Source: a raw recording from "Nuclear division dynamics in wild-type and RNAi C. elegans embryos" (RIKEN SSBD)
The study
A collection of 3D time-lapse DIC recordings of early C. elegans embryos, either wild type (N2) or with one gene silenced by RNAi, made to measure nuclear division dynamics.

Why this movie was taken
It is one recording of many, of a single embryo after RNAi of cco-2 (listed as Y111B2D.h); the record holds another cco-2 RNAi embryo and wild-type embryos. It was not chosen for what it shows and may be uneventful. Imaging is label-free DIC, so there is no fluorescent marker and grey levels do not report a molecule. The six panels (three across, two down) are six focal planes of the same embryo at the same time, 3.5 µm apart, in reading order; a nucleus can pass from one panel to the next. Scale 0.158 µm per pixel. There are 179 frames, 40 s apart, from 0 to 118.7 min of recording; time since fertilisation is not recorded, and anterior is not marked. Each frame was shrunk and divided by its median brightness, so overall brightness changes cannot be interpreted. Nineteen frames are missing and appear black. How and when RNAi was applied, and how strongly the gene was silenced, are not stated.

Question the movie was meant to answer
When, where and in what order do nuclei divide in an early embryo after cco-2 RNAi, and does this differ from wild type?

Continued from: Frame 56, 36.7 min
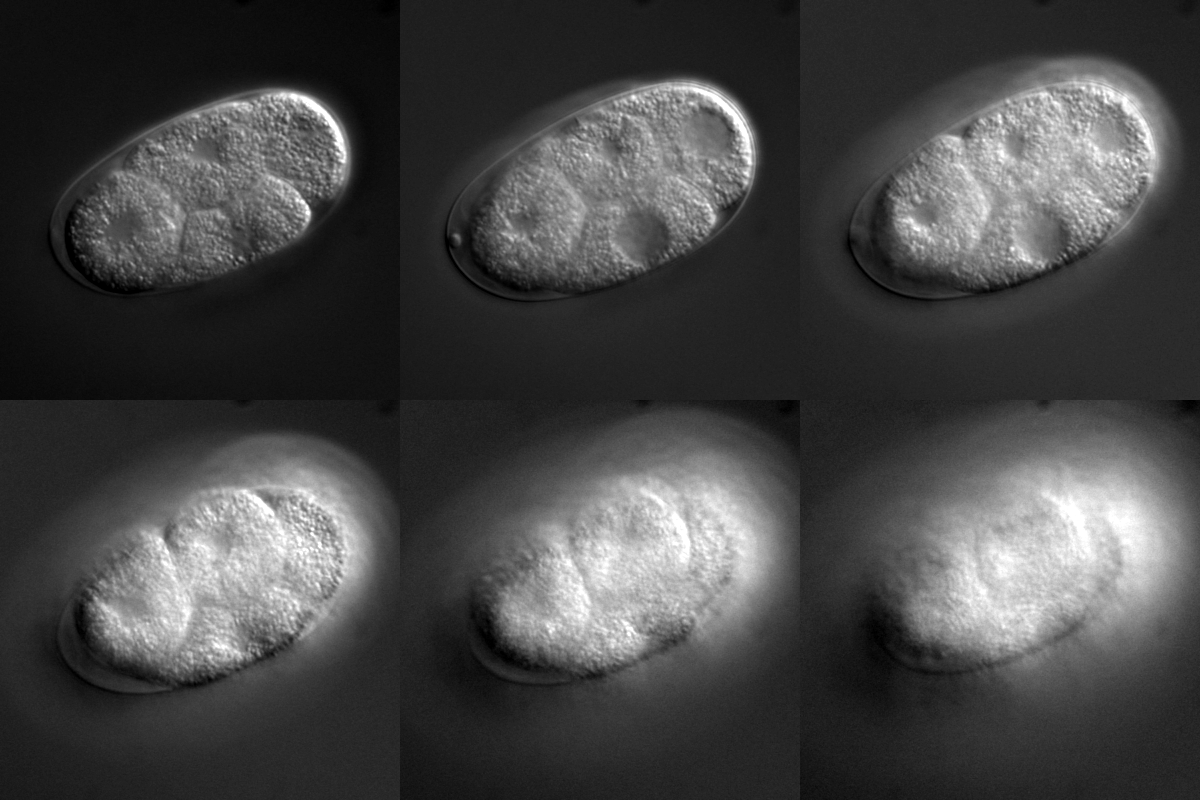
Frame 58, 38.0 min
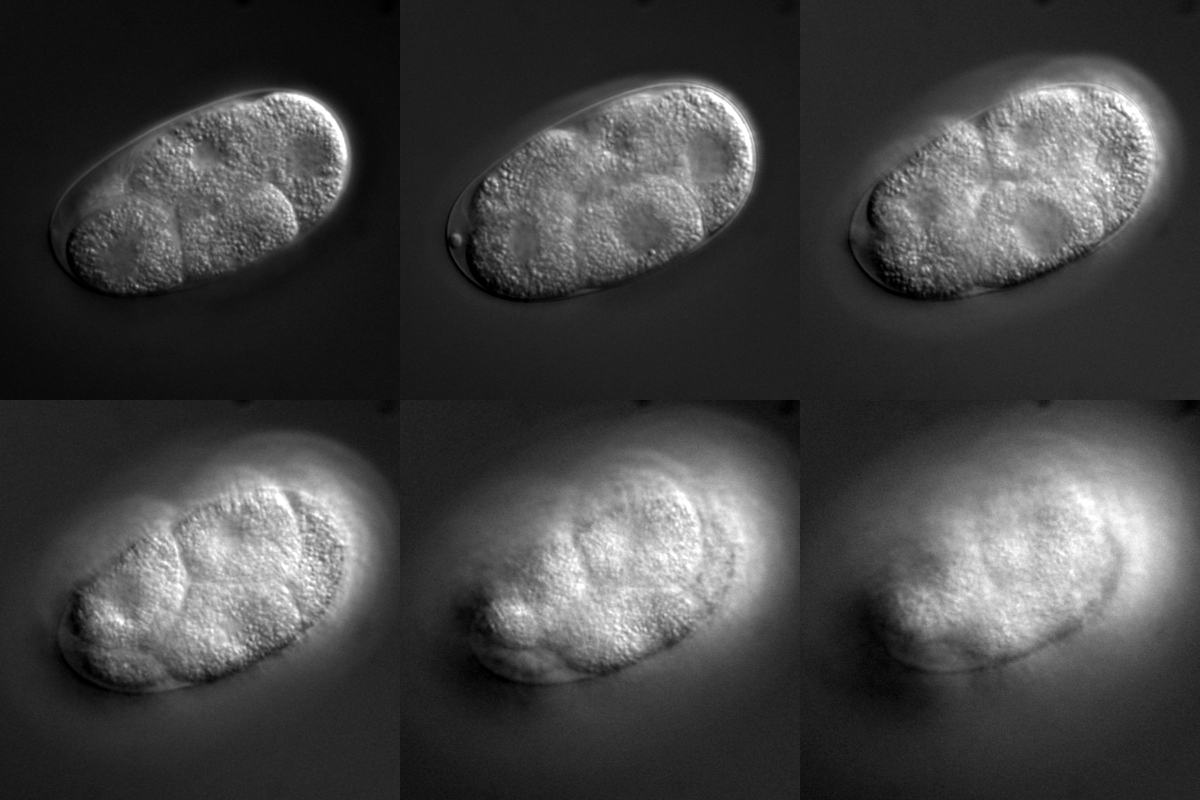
ABa and ABp are dividing almost together through the depth of the embryo, and their emerging daughters are skewing as they separate. By 38.0 min ABa's upper-plane part lies anterior and ventral, drawn away from the shell on its dorsal side, while its deeper part is rounded and more dorsal. ABp likewise reaches forward over ABa in the upper planes, while its deeper part is a sharply outlined cell further back. This supports the earlier suggestion of anaphase spindles near the viewing axis. The furrows lie nearly face-on, so completion of cytokinesis cannot be judged.

In wild type, chiral actomyosin flows help tilt these left-right spindles, moving left daughters anteriorly and establishing body handedness. The skew matches that pattern if the upper planes are the embryo's left, which fits unmirrored viewing from above.

EMS rounds up and its nuclear border softens by 38.0 min, so it is probably nearing or entering mitosis. P2 still holds a clear nuclear area, so it appears to lag behind.

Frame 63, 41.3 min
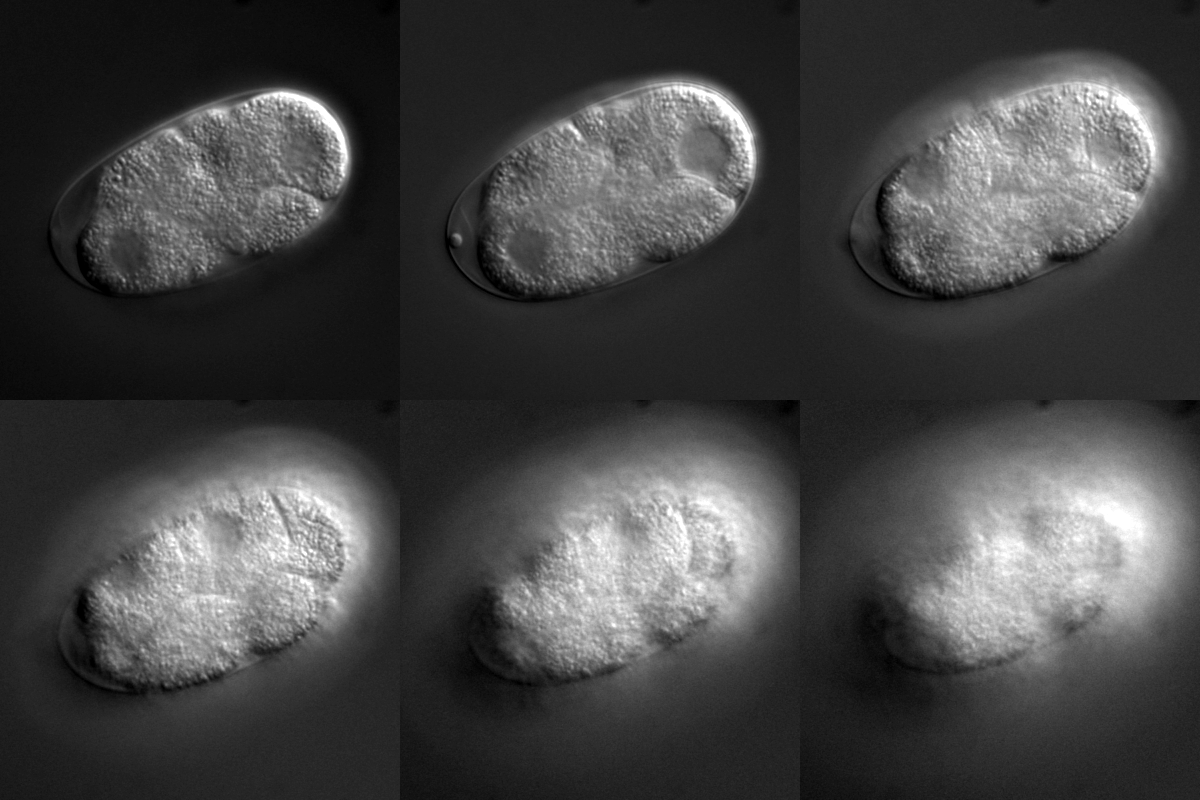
EMS has passed through mitosis and is starting to cleave, while P2 remains in interphase. EMS's softened nucleus is still recognisable at 38.7 min but diffuse by 39.3 min, so its envelope probably breaks down about 3 to 4 minutes after those of the AB daughters. EMS then lengthens along its ventral flank and extends beneath P2 by 40.7 min. At 41.3 min a ventral notch marks an incipient furrow between the presumptive MS anteriorly and E posteriorly; no complete partition is evident. In wild type, P2-derived Wnt and Src signalling helps turn this spindle anteroposteriorly, and the orientation here is compatible with that.

P2 keeps a sharply outlined nucleus, now clearest in the second plane, so the AB daughters, EMS, P2 order is holding. Smooth clear areas in ABa's and ABp's progeny at different depths, including a rounded one in the presumed ABal, are probably re-forming nuclei. The anterior cells also withdraw from the shell as EMS elongates and cleaves, probably reflecting cortical tension and repacking.

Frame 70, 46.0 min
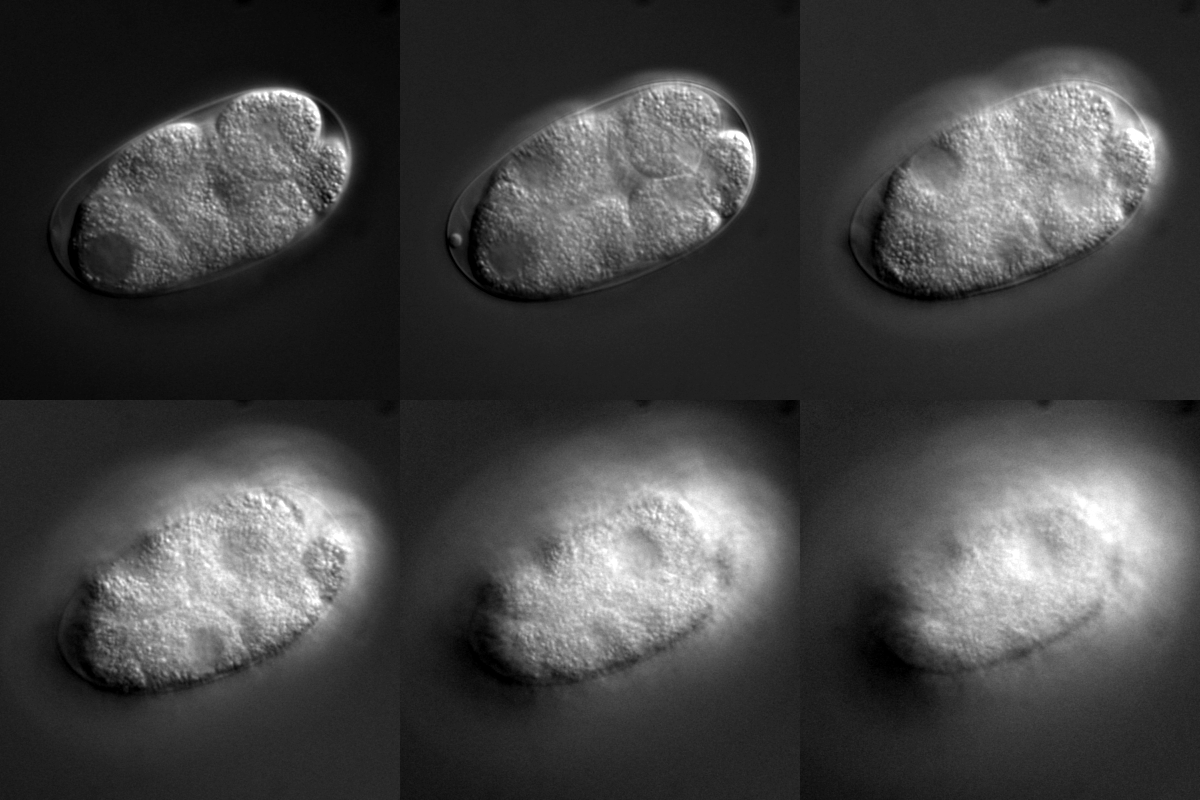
The embryo is reaching the eight-cell arrangement as EMS completes cleavage and P2 follows with its own division. By 42.0 to 42.7 min the ventral notch is a deep cleft, with rounded E behind it and MS in front. Both re-form nuclei: MS's first lies close to the new border, while E's is round and distinct by 44.7 min.

P2 keeps a recognisable nucleus at 42.0 min, but its outline is fuzzy by 42.7 min and gone by 44.7 min, probably 3 to 4 minutes after EMS's. By 46.0 min a deep indentation separates a larger dorsal cell, presumably C, from a small P3 at the posterior tip, near E; abscission cannot be judged. In wild type, PAR polarity reorients in P2, keeping germline determinants beside E; this placement is compatible with that.

Rounding of P2's daughters opens a posterior shell gap while the anterior cells relax and spread forward. AB granddaughter nuclei become distinct, so division order and unequal germline cleavage persist after cco-2 RNAi.

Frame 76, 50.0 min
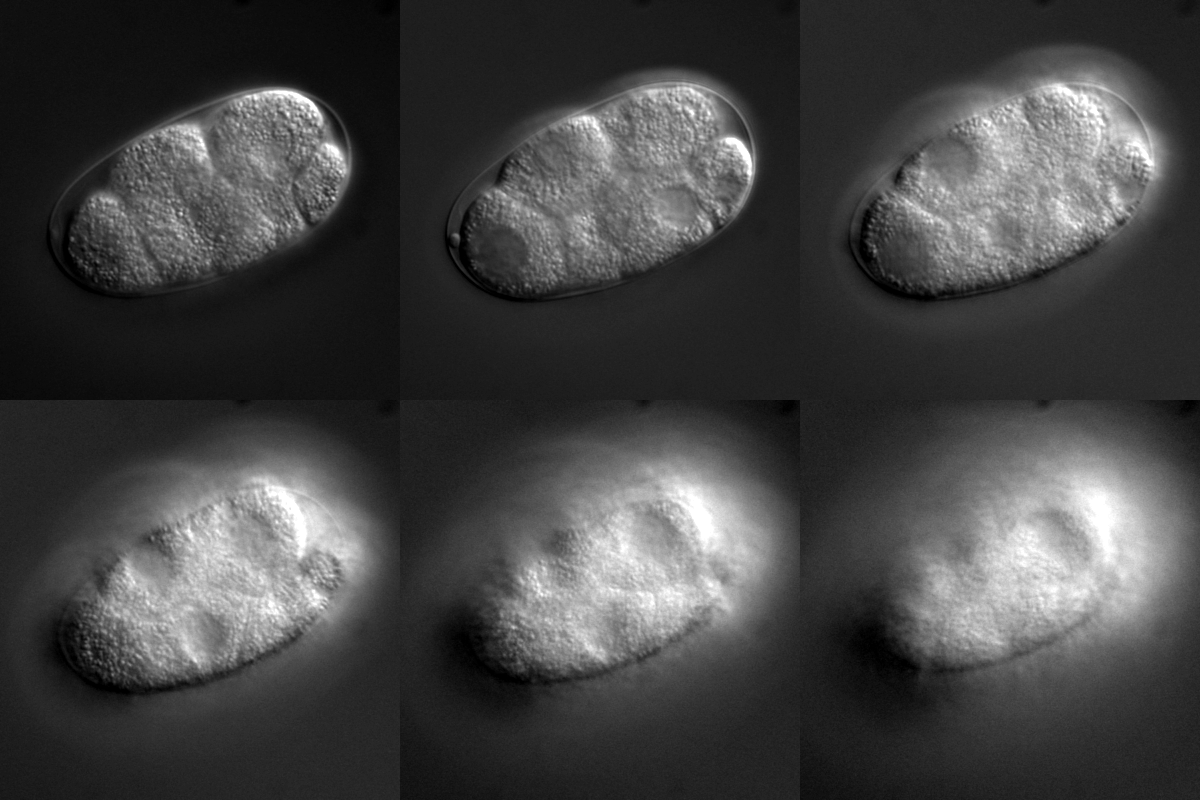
The embryo is mainly in interphase, growing nuclei while its cells shift and separate from one another. P3 becomes a compact cell in several planes, with a cleft opening between it and its dorsal neighbour, C, by 47.3 min. A small clear area within P3 by 50.0 min is probably its re-forming nucleus. C re-forms a nucleus too, seen in the top plane from about 47.3 to 48.7 min. A separate, deep posterior-dorsal nucleus lies several planes below it and is therefore probably ABpr's; it enlarges, as does E's between 48.0 and 50.0 min, probably through nuclear import.

ABal's nucleus moves deeper as E's becomes clearest in a shallower plane. These opposite shifts argue against simple focus drift and suggest nuclear positioning or cell rearrangement. MS's nucleus changes depth little.

Between 48.7 and 50.0 min, the upper anterior and dorsal cells round up and their clefts deepen. Rising cortical tension before the next AB divisions probably explains this, as in earlier rounds. However, ABal and its dorsal neighbour, probably ABpl, still have recognisable nuclei, so mitotic entry is not yet evident.

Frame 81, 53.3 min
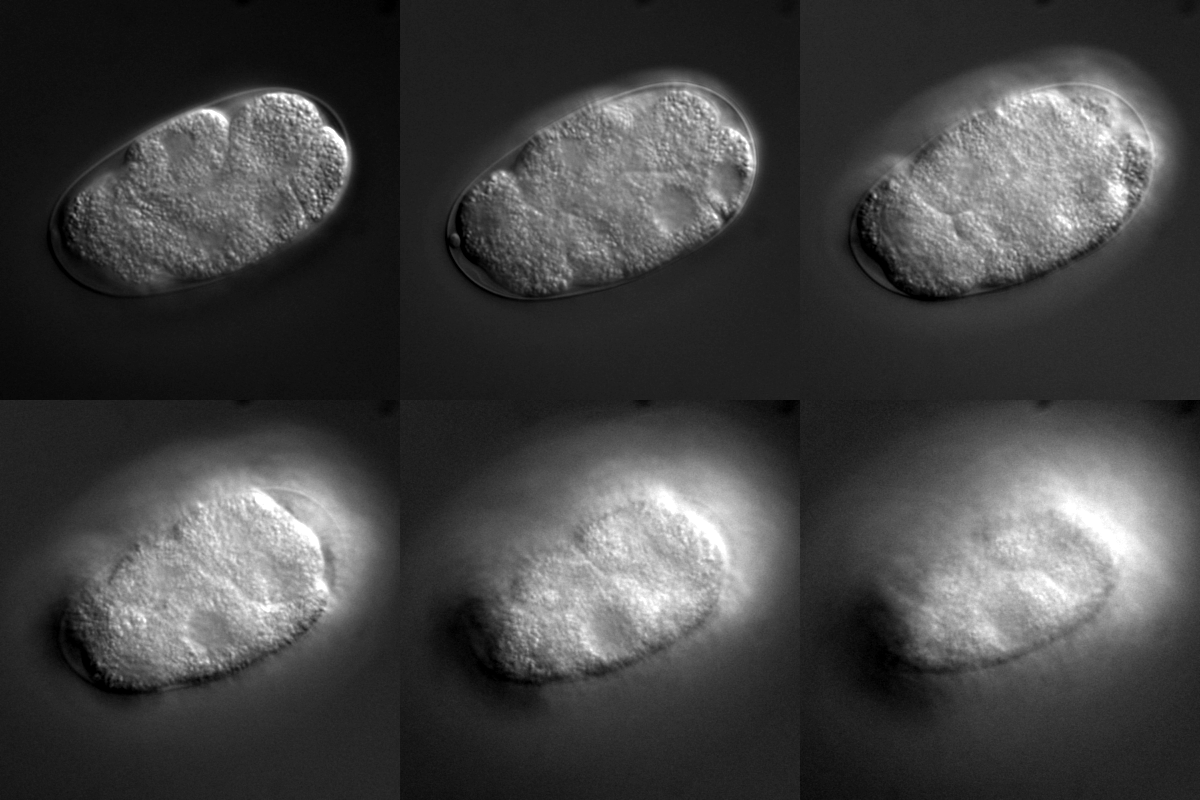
The AB granddaughters are entering mitosis as a near-synchronous group, while MS, E and P3 stay in interphase. Between 50.7 and 52.0 min, ABal and the presumed ABpl round up against sharp shared borders. ABal's nucleus blurs first, becoming diffuse by 52.0 min; ABpl's shrinks to a faint zone by 52.7 min and is gone by 53.3 min. The deep posterior-dorsal nucleus also fades by 52.7 to 53.3 min, in step with the others, as expected if it is ABpr's; ABar cannot be followed.

By 53.3 min, ABpl's bulge in the top plane holds a smooth clear patch and its clefts deepen, perhaps reflecting spindle elongation toward the viewer; no partition is resolved. C, behind it, shows no sign of cleaving. ABal pulls back from the anterior shell, consistent with mitotic cortical stiffening.

E and MS keep clear nuclei, so the AB lineage retains its lead. P3, also with a clear nuclear area, spreads along its neighbour and closes the upper posterior gap, probably as post-division cortical tension relaxes.

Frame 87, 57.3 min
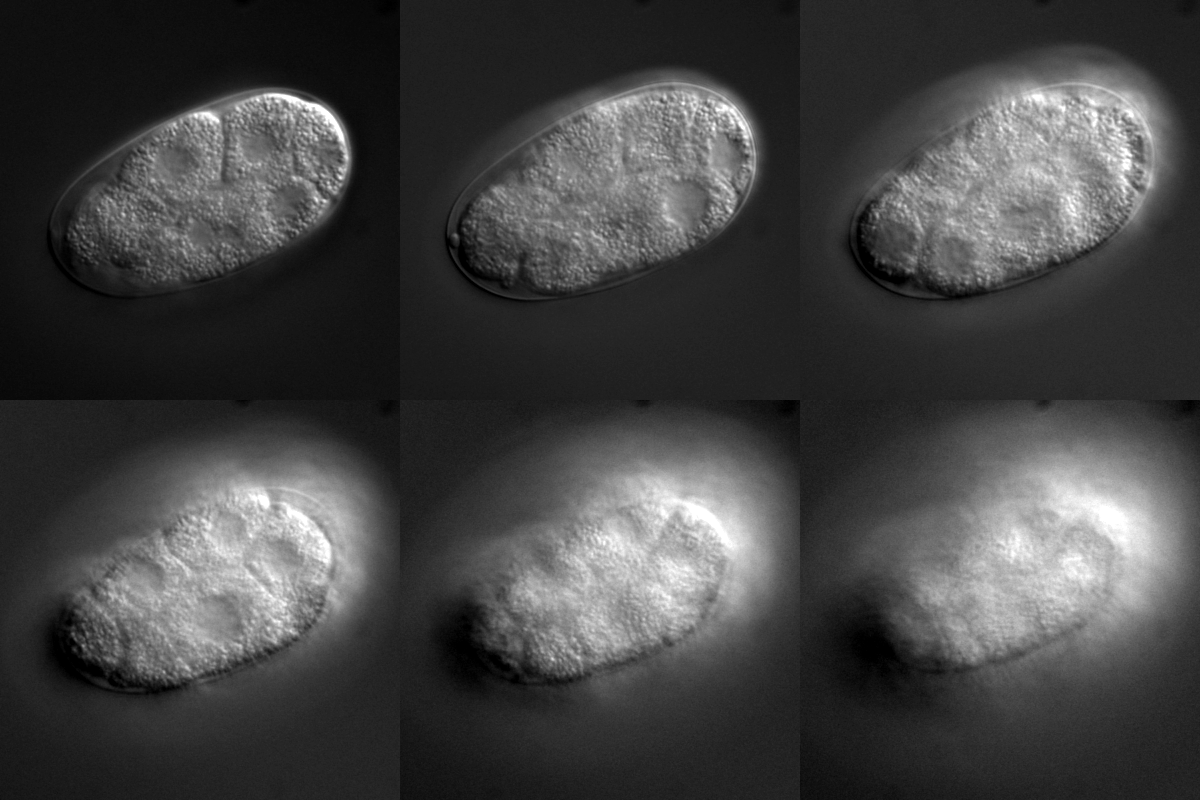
The AB granddaughters are cleaving and returning to interphase, taking the AB lineage toward eight cells. In the middle planes, a notch at the anterior end by 54.0 min deepens to separate two rounded cells, probably ABal's daughters. Each has a distinct, re-forming nucleus by 56.7 to 57.3 min. Deep posterior-dorsal lobes separate from 54.0 to 56.0 min, then show two nuclei in the fourth plane, probably ABpr's daughters. In the top plane, nuclei lie on both sides of the dorsal cleft. The anterior one is probably in an ABpl daughter, with a possible sister nucleus appearing ventral to it by 55.3 to 56.0 min. The posterior one lies in the large cell in C's place, which has stayed undivided throughout. ABar's cleavage is not clearly resolved.

As cortical tension probably falls after division, the cells flatten together and the anterior notch shallows. MS's nucleus becomes clear in a shallower plane, probably pushed there by repacking. It and E's nucleus remain intact, and P3 also keeps a clear nuclear area, so AB's lead persists. ABal's envelope broke down about 17 min after ABa's, close to the preceding AB interval, so this AB branch shows no obvious progressive slowing.

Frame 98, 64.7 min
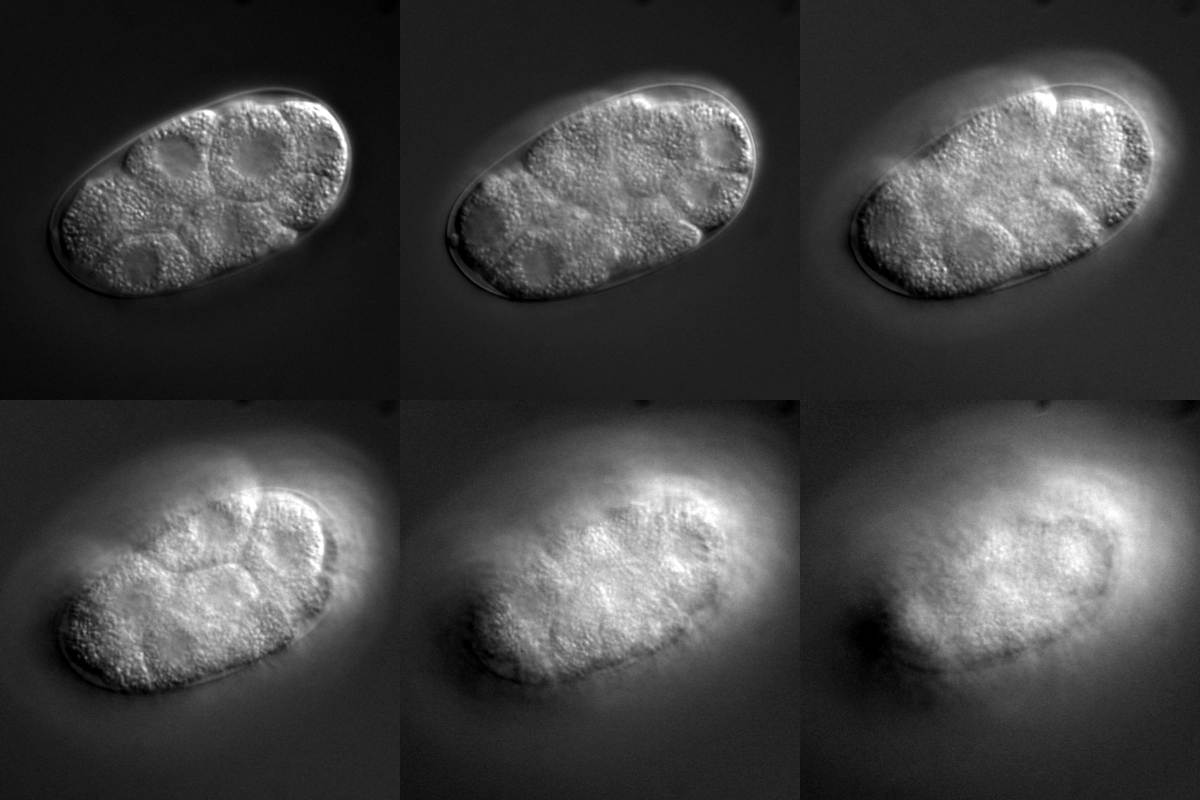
MS and E are now passing through mitosis, while their AB neighbours are in interphase. E's nucleus is round and sharp at 58.7 min and still recognisable at 59.3 min. By 60.7 min E is a rounded cell without a crisp nucleus, so its envelope broke down at about 60 min, roughly 7 to 8 minutes after those of the AB granddaughters. MS's nucleus is indistinct by 61.4 min, and a rounded, nucleus-free cell stands out in the fourth plane. By 63.4 min a notch cuts the posterior ventral flank, and separate cells with re-forming nuclei flank it by 64.7 min. One new nucleus lies near the ventral surface in the third plane and another nearer the posterior tip; these are probably Ea's and Ep's. Crowding prevents pairing MS's daughters, and which of MS and E divided first cannot be read.

A deep ventral cleft opens in the middle planes by 60.7 to 61.4 min behind a rounded anterior cell, then narrows by 64.7 min. Transient mitotic stiffening of MS and E probably pulled them from that neighbour before they relaxed.

The anterior AB-derived nuclei stay distinct, and both dorsal top-plane nuclei become crisp. The posterior one, in C, is especially large, so C is still in a longer interphase. P3 retains a clear nuclear area, so the germline also lags.

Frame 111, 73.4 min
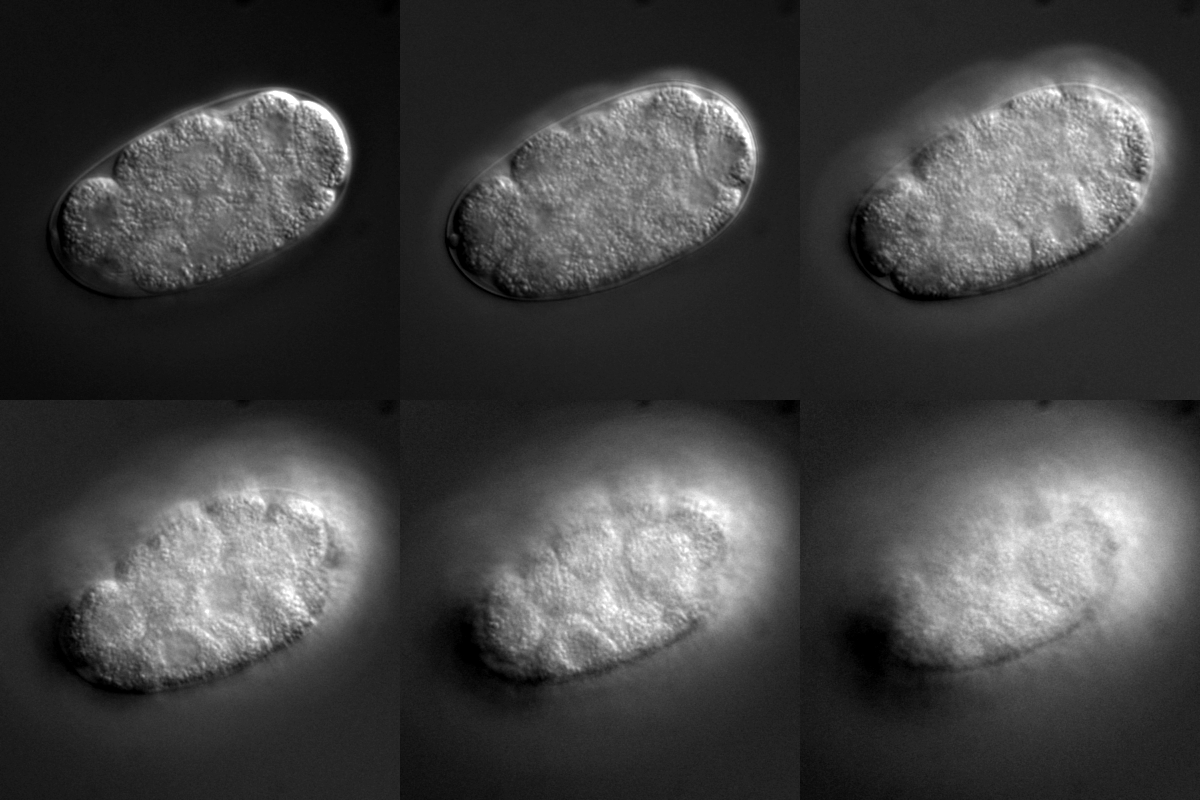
C has divided after MS and E, and the AB lineage is now entering its next mitotic round. C's large nucleus, beneath the posterior dorsal surface, is sharp at 66.0 min and diffuse by 66.7 min; the cell then rounds, elongates and splits by about 68 to 69 min, with smaller nuclei in its place by 70.7 min. Breakdown comes roughly 22 to 23 minutes after P2's, longer than the AB cycles, as is usual for this lineage in wild type.

The large anterior ventral nucleus, probably in an ABal daughter, keeps enlarging through 70.7 min and is still outlined at 72.0 min, but is gone by 73.4 min, so its envelope broke down between those times. The anterior dorsal top-plane nucleus is fading by then too, and the embryo's outline becomes scalloped. A deep dorsal cleft isolates a rounded anterior cell in several planes, probably through mitotic cortical stiffening; cleavage is not established. Breakdown comes about 20 minutes after ABal's, longer than the preceding 17. Wild-type cycles also lengthen as cells get smaller [PMC4309120], so this alone does not show a respiratory effect.

P3, near the posterior tip, and the presumed Ea and Ep keep clear nuclei, so the germline and gut precursors remain in interphase.

